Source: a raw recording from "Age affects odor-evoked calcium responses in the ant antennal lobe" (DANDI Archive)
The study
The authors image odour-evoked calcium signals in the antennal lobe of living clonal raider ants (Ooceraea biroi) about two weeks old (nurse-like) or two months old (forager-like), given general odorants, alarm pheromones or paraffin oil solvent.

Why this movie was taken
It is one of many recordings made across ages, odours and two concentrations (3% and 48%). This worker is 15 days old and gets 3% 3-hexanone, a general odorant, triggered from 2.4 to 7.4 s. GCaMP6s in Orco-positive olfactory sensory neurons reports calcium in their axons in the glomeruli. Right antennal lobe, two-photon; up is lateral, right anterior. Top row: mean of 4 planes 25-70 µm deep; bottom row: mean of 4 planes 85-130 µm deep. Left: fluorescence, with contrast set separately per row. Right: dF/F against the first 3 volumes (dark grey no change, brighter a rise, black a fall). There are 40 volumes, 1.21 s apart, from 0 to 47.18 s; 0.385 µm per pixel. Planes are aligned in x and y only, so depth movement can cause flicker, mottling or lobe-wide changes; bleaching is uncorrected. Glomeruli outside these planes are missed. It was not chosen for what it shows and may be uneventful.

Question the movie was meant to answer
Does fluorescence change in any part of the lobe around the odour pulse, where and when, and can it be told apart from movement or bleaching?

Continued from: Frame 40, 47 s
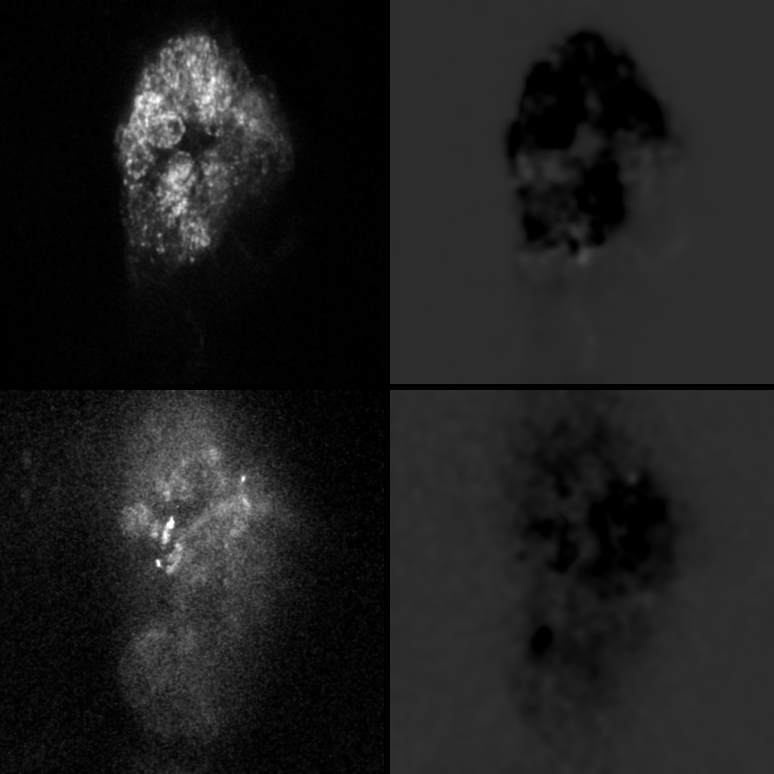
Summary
Orco-positive sensory neurons carry odour signals from the antenna into the antennal lobe. There, receptor-specific axons are expected to share a glomerulus, and GCaMP6s should brighten when spikes admit calcium into their terminals. At 0 s, baseline fluorescence shows packed superficial glomeruli, some ringed, above hazier deep tissue. From 5 s, during the 3-hexanone trigger, a posterior-edge glomerulus brightens. At 6 s the deep anterior and medial neuropil follow, peaking at about 44% and 51% as the trigger ends and declining over the next several seconds. The posterior-edge glomerulus peaks at about 32% at 8 s and falls slowly, reaching baseline near 36 s. Movement overlaps this: deep lateral rings appear and vanish, the superficial anterior edge reverses by 10 s, and anteromedial and anterior glomeruli keep changing sign, with large transient shifts at 21 and 38 s. Lateral superficial glomeruli hold steady until about 8 s, then darken by about a quarter. Bleaching alone should be steepest at first, so lasting displacement or lower terminal calcium may add to it.

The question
Fluorescence does change around the pulse, and part of that change is probably odour-driven. The deep anterior and medial rise is the strongest evidence. It outlasts the superficial reversal at 10 s, and its pattern differs from the swings at 21 and 38 s, which resemble each other. It recurs in another 3-hexanone trial of this ant. An alarm pheromone evokes a similar deep pattern later and more strongly, so the rise is neither unique to this odour nor locked to the trigger itself. The posterior-edge glomerulus steps up at 5 s in both 3-hexanone trials, not with alarm pheromone, and does not follow the swings. However, its shell becomes crisper here and it never dims as far as its neighbours, so a lasting displacement remains possible. The superficial anterior-edge rise cannot be separated from movement. A deep posterior patch darkens from 4 s in all three trials and is not specific to the odour. Solvent trials of this ant, which I have not seen, would be needed to exclude odour-triggered movement.

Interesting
1. Several glomeruli appear as rings, clearest at 7–8 s. Sensory terminals may line the shell around cores of unlabelled dendrites; in hornets, sensory axons clasp the glomerulus's outer rim [PMC5469875]. I am fairly confident of the rings, less of their cause. Co-labelling sensory axons and projection neurons in fixed lobes would test it.

2. The lobe seems to revisit similar positions: anterior or anteromedial loss accompanies outlines or a filament beyond the neuropil at 16, 27 and 47 s. Muscle contraction or haemolymph pumping could drive this. Recurrence is moderately convincing, the cause a guess. Filming the body during faster volumetric imaging with a calcium-insensitive marker would test it; solvent trials would show whether odour triggers movement.

3. Small deep clumps stay bright while surrounding glomeruli dim. They could be axon bundles, autofluorescent material or trachea; I cannot choose between them. Emission spectra, unlabelled siblings and a membrane or tracheal stain would help.

